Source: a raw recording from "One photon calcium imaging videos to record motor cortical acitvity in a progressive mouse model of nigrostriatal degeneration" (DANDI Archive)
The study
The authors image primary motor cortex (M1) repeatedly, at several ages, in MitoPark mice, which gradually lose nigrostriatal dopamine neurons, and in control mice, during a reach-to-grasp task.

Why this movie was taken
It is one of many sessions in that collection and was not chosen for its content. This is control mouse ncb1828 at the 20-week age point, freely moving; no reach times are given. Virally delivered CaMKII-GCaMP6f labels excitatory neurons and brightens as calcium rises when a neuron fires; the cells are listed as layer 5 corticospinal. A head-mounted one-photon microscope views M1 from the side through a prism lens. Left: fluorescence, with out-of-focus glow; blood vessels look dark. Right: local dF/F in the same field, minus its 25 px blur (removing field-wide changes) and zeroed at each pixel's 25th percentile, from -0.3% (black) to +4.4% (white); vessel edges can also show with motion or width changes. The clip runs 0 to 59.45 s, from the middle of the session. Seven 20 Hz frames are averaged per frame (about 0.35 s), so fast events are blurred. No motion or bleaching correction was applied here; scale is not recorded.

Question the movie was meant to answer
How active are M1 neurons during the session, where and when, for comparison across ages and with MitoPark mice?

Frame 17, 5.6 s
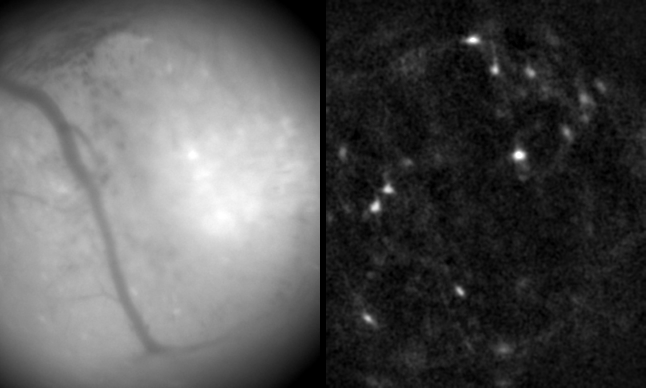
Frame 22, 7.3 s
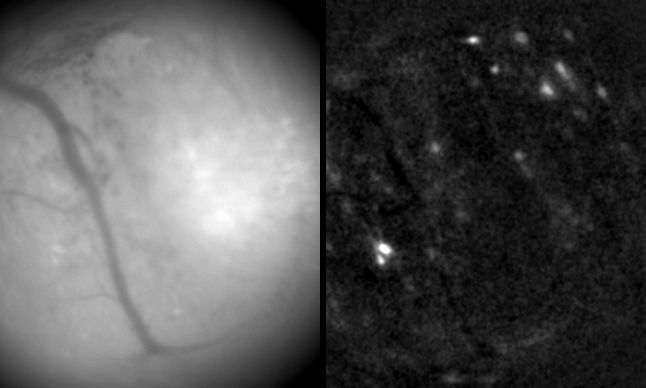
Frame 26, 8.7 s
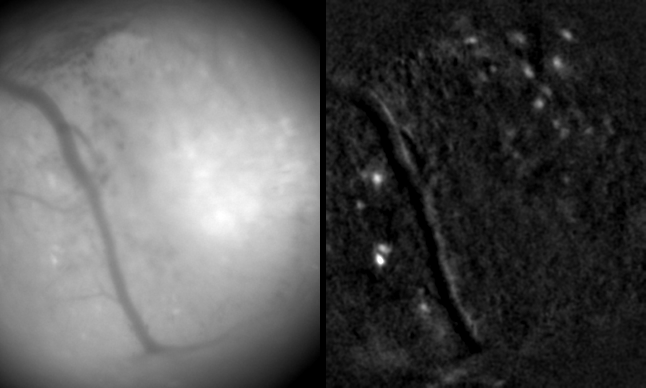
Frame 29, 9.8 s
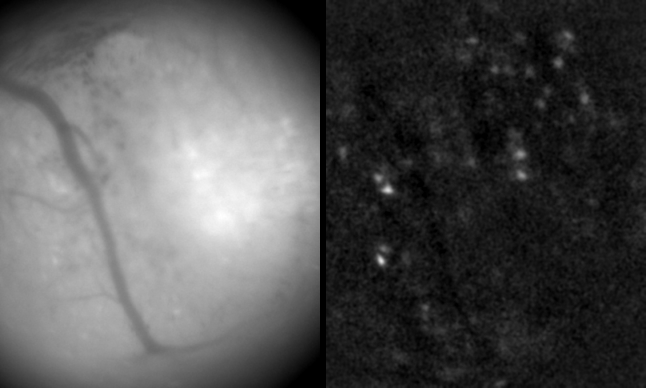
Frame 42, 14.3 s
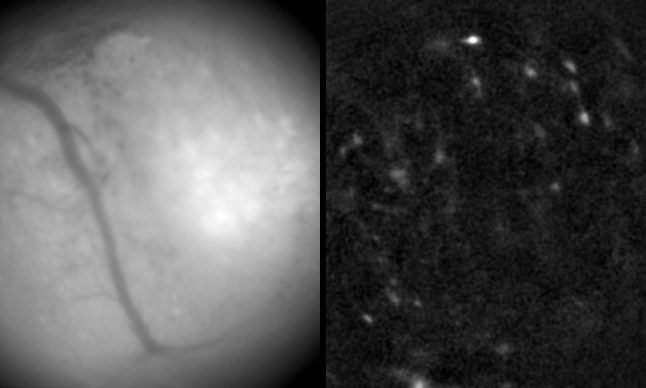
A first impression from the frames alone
A multi-cell firing pattern at 4.9-5.6 s largely returns at about 13.3 s and partly at 32.2-32.5 s. Seen: at 4.9-5.6 s and again at 13.3 s, signals appear at what look like the same sites: the adjacent pair across the vessel, a field-edge cell above it, a small site by the vessel, a diffuse site just beyond the vessel, the horizontally elongated topmost cell, the lower-edge cell and a diffuse spot near the vessel's lower bend. At 32.2-32.5 s the pair, the small site and the diffuse site return with the same central-glow cell and lower-vessel cell seen at 5.6 s. The notes and summary describe one recurring pair, not this wider set. Inference: a distributed corticospinal ensemble may be reactivated, perhaps at a repeated movement phase. With over 100 active sites some overlap is expected by chance, and the sites were matched by eye.

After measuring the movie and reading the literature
A group of motor cortex sites fires twice
In a one-minute recording from one freely moving mouse, eight scattered bright sites in motor cortex rose together at about 5 seconds and again at about 13 seconds, a closer match than time-shifted data give, while a return of some of them at 32 seconds is less certain.

The decisive test of the cause cannot be run: there are no reach times, video or posture for this clip. What can be tested is whether the same sites really fire together again.

They do. All eight sites named for the episodes at 5 s and 13 s rise in both, at matching positions (within about 1 px, 3 px for a diffuse one), with image motion of 0.15 px or less. The fluorescence panel agrees, weakly for four sites. Five or more of the eight are up together only in these two episodes, though they were chosen from them, so that count is circular.

Across all 144 detected sites the two episodes match at r=0.48, rarely reached anywhere in independently shifted traces (p about 0.002). Keeping one site per 25 px preserves this (p=0.016). Several results weaken it. Removing slow drift gives p=0.010-0.090. Without the named sites the match is not exceptional clip-wide (p=0.19). Only 8 of 37 starting sites are shared, 4.5 expected, p=0.036 uncorrected, and 5.5% of window pairs share as many onsets. With drift removed, frames 35 and 84 match better. The group is a small core in changing activity, and six of its eight sites also fire in four or more episodes each.

At 32 s all six named sites rise, but two sites alone start in all three episodes, and the clip-wide test depends on the analysis (0.14-0.86, or 0.013-0.113 with drift removed, against the first episode). No fixed firing order survives: rho 0.78 in a coarse test, 0.25 in a finer one.

Matches beyond chance occur in two of five other movies under every setting, including this mouse at 16 weeks. One MitoPark and one control movie depend on settings and one MitoPark movie shows none. This says nothing about parkinsonism.

The likeliest cause, untested, is a repeated movement, posture or state engaging correlated excitatory cells; head motion does not show a common event. The shift test shows repeated co-activity, not storage or replay. Averaging to 0.35 s blurs order, side projection may merge cells, and the one-minute excerpt limits the claim to two or three episodes. The sites cannot be called corticospinal: the authors use a red label absent here.

The preprint reports grasp-aligned clusters but, in the passages read, not this recurrence. Recurring ensembles tested with the same shift control are published for visual cortex (PMC8376248). What is left is one modest instance in M1 of a moving mouse.

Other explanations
1) Chance overlap plus selection of the best moments: about 13% for E1/E2. Against: whole-clip similarity p about 0.002. For: onset surplus only p=0.036 uncorrected, 5.5% of window pairs share as many onsets, p up to 0.090 with drift removed, p=0.19 without the named sites. For E3 it is not excluded.
2) Internally generated reactivation without repeated movement: about 8%; nothing here separates it from behaviour.
3) One neuron counted as several sites (dendrites, scattered light): about 6% as the full explanation. Against: 25 px thinning keeps r=0.61, p=0.016, and sites part company at E3. The diffuse and bend sites may be out-of-focus cells or neuropil.
4) Motion, focus or vessel artefact: about 3%. Shifts 0.15 px or less, left panel agrees.
5) Fixed firing order: not supported. Coarse onsets rho 0.78, n=8, p=0.017; half-rise times rho 0.25, n=15, p=0.18.
PROCESSING: 7-frame averaging (0.35 s) merges events, so co-activity cannot be called synchronous and order is poorly resolved; it is unlikely to create a match 24 frames apart. One-photon side projection can merge cells at different depths into one site. The 25 px blur subtraction is excluded as sole cause by the left panel. The 60 s excerpt (1,197 of 25,045 raw frames) limits the claim to two or three episodes and could make a commonplace match look special.

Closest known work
Nearest opened: PMC8376248 (passages): recurring ensembles in mouse visual cortex layer 2/3, found by frame-vector similarity with circular-shift surrogates. Same: concept and nearly the same test. Differs: area, layer, two-photon imaging, many repeats, followed for weeks. Left as new: only an instance in M1 of a freely moving mouse, two or three episodes in one clip.
PMC13252005 (opened, passages): same dataset; clusters aligned to reaches across trials, no within-session recurrence in the passages read.
PMC10175564 (opened, passages): corticospinal ensembles with temporal activation during precision pulls; trial times known.
PMC9620742 (abstract only): most layer 5B motor cortex neurons respond alike to different movements.
PMC13331482 (abstract only): intermingled subpopulations in mouse sensorimotor cortex during reach-to-grasp.

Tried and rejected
First similarity null was wrong: rolled traces made the first and last frames neighbours, giving p=1.0 for the maximum; corrected with circular lag exclusion. The earlier draft's statement that MitoPark movies do not reach the criterion did not hold: other6 does at longer lags or with drift removed, and other3 fails with drift removed. The earlier draft also called the episode simply non-unique: the higher-ranked pairs 102/120 and 110/126 are only 16-18 frames apart and drop out at lags of 20+ frames, but 35/84 outranks E1/E2 once drift is removed. Fixed sequence rejected. The stripe index exceeds its null in 5 of 6 movies, but unequal rise times after a common onset could do this, so it is not used. A common jolt after each episode rejected. Field brightness z -1.7 to +1.2 without common sign, and active fraction 0.10-0.15 against a median of 0.15, so the episodes are not unusually bright or busy.

